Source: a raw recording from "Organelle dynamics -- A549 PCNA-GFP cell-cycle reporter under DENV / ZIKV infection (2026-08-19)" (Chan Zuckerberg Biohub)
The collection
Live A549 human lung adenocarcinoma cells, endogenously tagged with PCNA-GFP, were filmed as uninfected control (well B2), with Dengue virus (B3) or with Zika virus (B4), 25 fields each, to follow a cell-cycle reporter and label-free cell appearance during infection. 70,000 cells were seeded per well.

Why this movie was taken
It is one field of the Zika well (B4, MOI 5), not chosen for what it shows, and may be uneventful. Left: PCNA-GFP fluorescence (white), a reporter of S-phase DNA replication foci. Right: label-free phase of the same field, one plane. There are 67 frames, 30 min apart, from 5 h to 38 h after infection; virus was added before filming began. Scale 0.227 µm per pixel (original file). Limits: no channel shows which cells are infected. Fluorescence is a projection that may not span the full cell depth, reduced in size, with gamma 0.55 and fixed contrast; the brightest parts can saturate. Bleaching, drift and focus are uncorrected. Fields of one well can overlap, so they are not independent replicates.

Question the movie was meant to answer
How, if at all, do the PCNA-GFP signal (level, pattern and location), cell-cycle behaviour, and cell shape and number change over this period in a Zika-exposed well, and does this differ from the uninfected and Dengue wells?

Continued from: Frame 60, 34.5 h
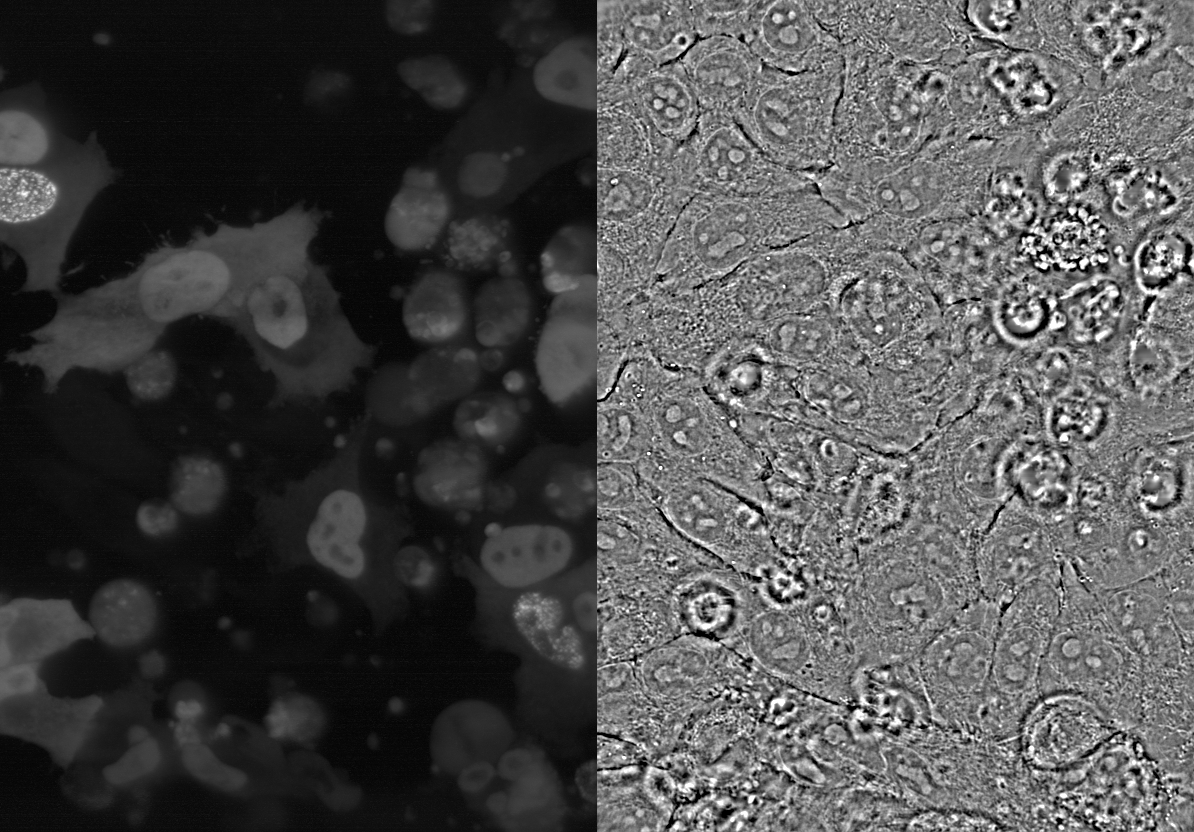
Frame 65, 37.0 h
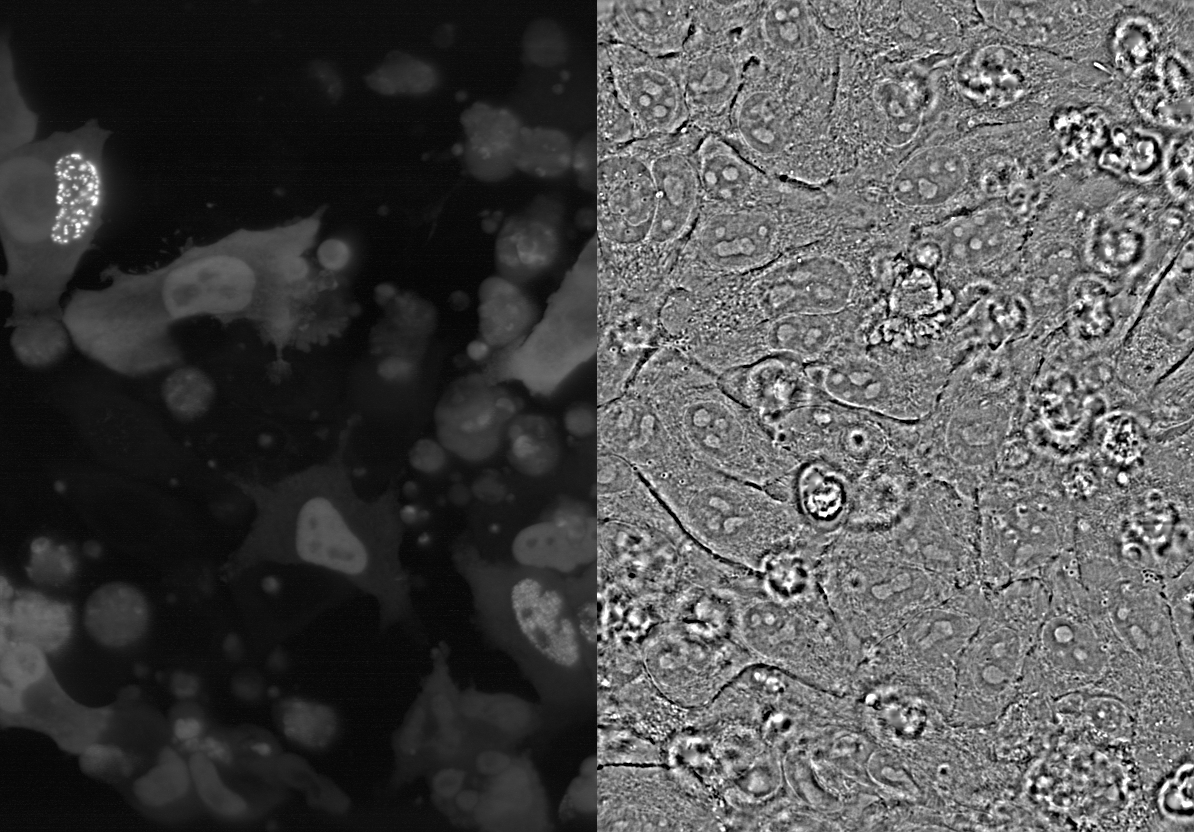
Death now takes a tagged cell that never cycled. Its smooth nucleus lay beside the left G2-like nucleus from the start of filming and showed no foci or division for some 31 hours. In its last hours PCNA rings a dark centre, and by 37.0 h the nucleus is lost in a shrunken, blebbing body beside a compact PCNA sphere. The dark centre could be a fused nucleolus, an indentation or overlying material. A left-edge cell blebs apart by 35.5 h, and an untagged cell blebs then compacts by 36.5 h, so death is not restricted to PCNA-GFP cells.

The upper-left G2 cell divides instead of disappearing: at 35.0 h its PCNA is diffuse in a rounded body, about 2 hours after S phase, and by 37.0 h one dim daughter has a round nucleus pressed against the neighbour. That neighbour's nucleus develops larger, brighter foci, advancing through late S, and bends into a crescent.

The lower-right mitosis separates into two rounded bodies at 35.0 h, confirming a G2 of about two hours. They re-spread raggedly by 36.5 h with only ill-defined PCNA-richer patches for nuclei. The right-edge mitotic cell also spreads without a clear PCNA-filled nucleus; slow import or failed exit is possible. The lower right-hand nucleus continues replicating.

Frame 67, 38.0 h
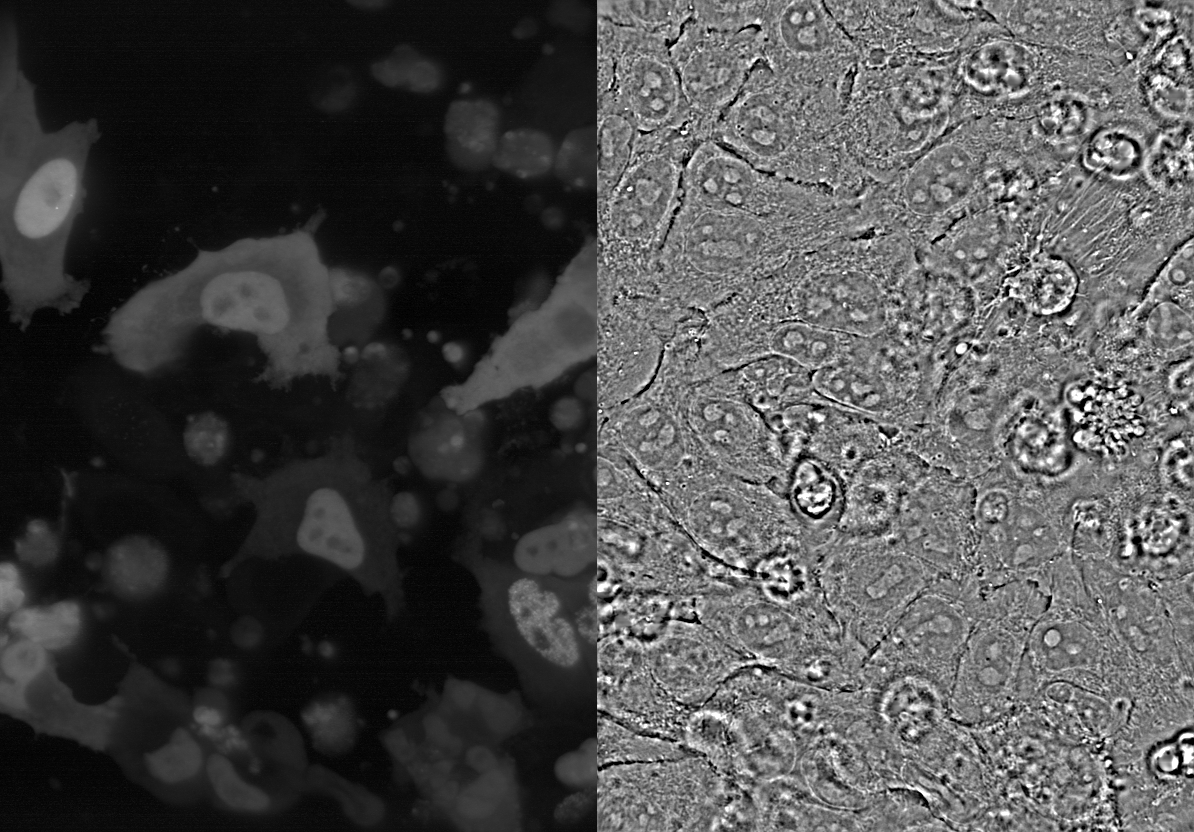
The upper-left nucleus completes replication: its dense late-S foci are reduced to a few specks by 37.5 h, and at 38.0 h PCNA is almost evenly spread, so it is essentially in G2. It also relaxes from a crescent to an oval as its neighbour's new daughter nucleus moves away, so the bend was probably mechanical. The lower right-hand nucleus still replicates, about 3.5 hours after foci appeared.

Nuclear recovery after mitosis is uneven. The upper-left daughter had a nucleus about two hours after division, while the lower-right pair shows only ill-defined PCNA-richer patches after three. In the right-edge cell a nuclear outline is visible but PCNA is lower inside it than in the cytoplasm, about four hours after mitosis, suggesting delayed import.

The left nucleus ends the movie as it has been since 11.5 h: smooth, undivided, and far less concentrated over its cytoplasm than before. A G2 of over 26 hours is no normal G2, so this cell is probably arrested.

Right of centre, an apparently untagged cell blebs violently, probably dying; another rounds up on retraction fibres, which could be mitosis or death. The body that lost its ring-like nucleus becomes smoother and dimmer, supporting death. By 38 h, survivors still cycle amid many deaths; the movie carries no label that could tie them to Zika.

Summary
A549 cells copy their DNA in S phase, when PCNA-GFP gathers at replication sites. PCNA is smooth in G1 and G2 and spreads through the cell when the nuclear envelope breaks down in mitosis. From 5 to 11.5 h the culture cycled asynchronously: fine foci gave way to coarse late-S foci, then smooth G2 nuclei, and several cells divided. S phases followed from start to end lasted about 9.5 to 14.5 h, and most cells spent 1 to 3.5 h between losing foci and entering mitosis. One did not: the left nucleus finished S at 11.5 h and neither divided nor replicated again by 38 h.

Sustained losses began with an upper-left division, whose two daughters became smooth, apparently dead spheres by 14.5 and 15.5 h. A binucleate cell entered an apparently multipolar mitosis at 20 h and was dying at 22 h. From 23 h deaths multiplied: two S-phase nuclei fragmented (24.0 and 27.5 h), the two central daughters died by 29 h without visible replication, and both daughters of a 23 h division died (28.0 and 33.5 h). Blebbing and nuclear fragmentation suggest apoptosis. Yet survivors still entered S phase (34.5 h), divided (33 to 35 h) and finished replication (38 h) within a layer of mostly untagged, attached cells.

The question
PCNA patterns follow the normal cycle, and PCNA moves at mitosis and death. Foci-bearing nuclei become scarcer: about nine at 5 h, three at 30 h, and one clear example plus a partial one at the edge at 38 h. Replication is not blocked. Total PCNA fluorescence in the field hardly changes, but bleaching and focus are uncorrected.

The comparison is informative about death. The share of the phase image with the coarse contrast of blebbing and rounded cells rose from 13 to 48% here, from 20 to 31% in a second Zika field and from 26 to 46% in a Dengue field. Three uninfected fields started at 7 to 8% and ended at 8 to 14%, with mostly intact layers. Recognisable nuclei increased in the controls (8 to 11, 10 to 15, 8 to 16) and fell in the virus-exposed fields (17 to 12, 19 to 10, 27 to 22). Accumulating death therefore goes with virus exposure, and Zika and Dengue are not clearly separated. As the controls were filmed the same way, light alone is unlikely to explain it. There is one well per condition, starting density differs, fields may overlap and infection is unlabelled, so Zika as the cause of any single death is unproven.

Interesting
1. The central sisters, born near 11 h, showed no foci for about 17 h and died within about an hour of each other. All four probable daughters of the two upper-right cells, whose S phases had lasted about 14 h, also seem to have died within 10 h of birth. Shared inherited proteins, infection, or damage carried from a stressed S phase would fit; the timing is clearer than the cause. Track sister pairs and S-phase length in all wells with p21, caspase and viral reporters.

2. The binucleate cell's nuclei ended S phase about an hour apart yet released PCNA together at 20.0 h, and the body then split into apparently three compartments that died. Shared cytoplasm may synchronise entry while surplus centrosomes spoil division. I am fairly confident of the joint entry, less so of the three-way split. Image tubulin, centrosomes and chromatin in binucleate cells with and without virus.

3. The left cell stayed smooth for over 26 h after S phase while PCNA in its nucleus fell from about 5.6 to 1.8 times its cytoplasm by 34.5 h, and the right-edge cell kept a PCNA-poor nucleus about four hours after mitosis. G2 arrest with PCNA loss could explain the first and slow re-import the second. In Huh7 cells Zika reduces several nucleoporins by 24 h and its protease can disrupt nuclear pores (PMC7354628), so impaired import is a testable guess, with low confidence from two cells. Film an NLS import reporter with lamin, a G2 marker and viral antigen in all three wells.

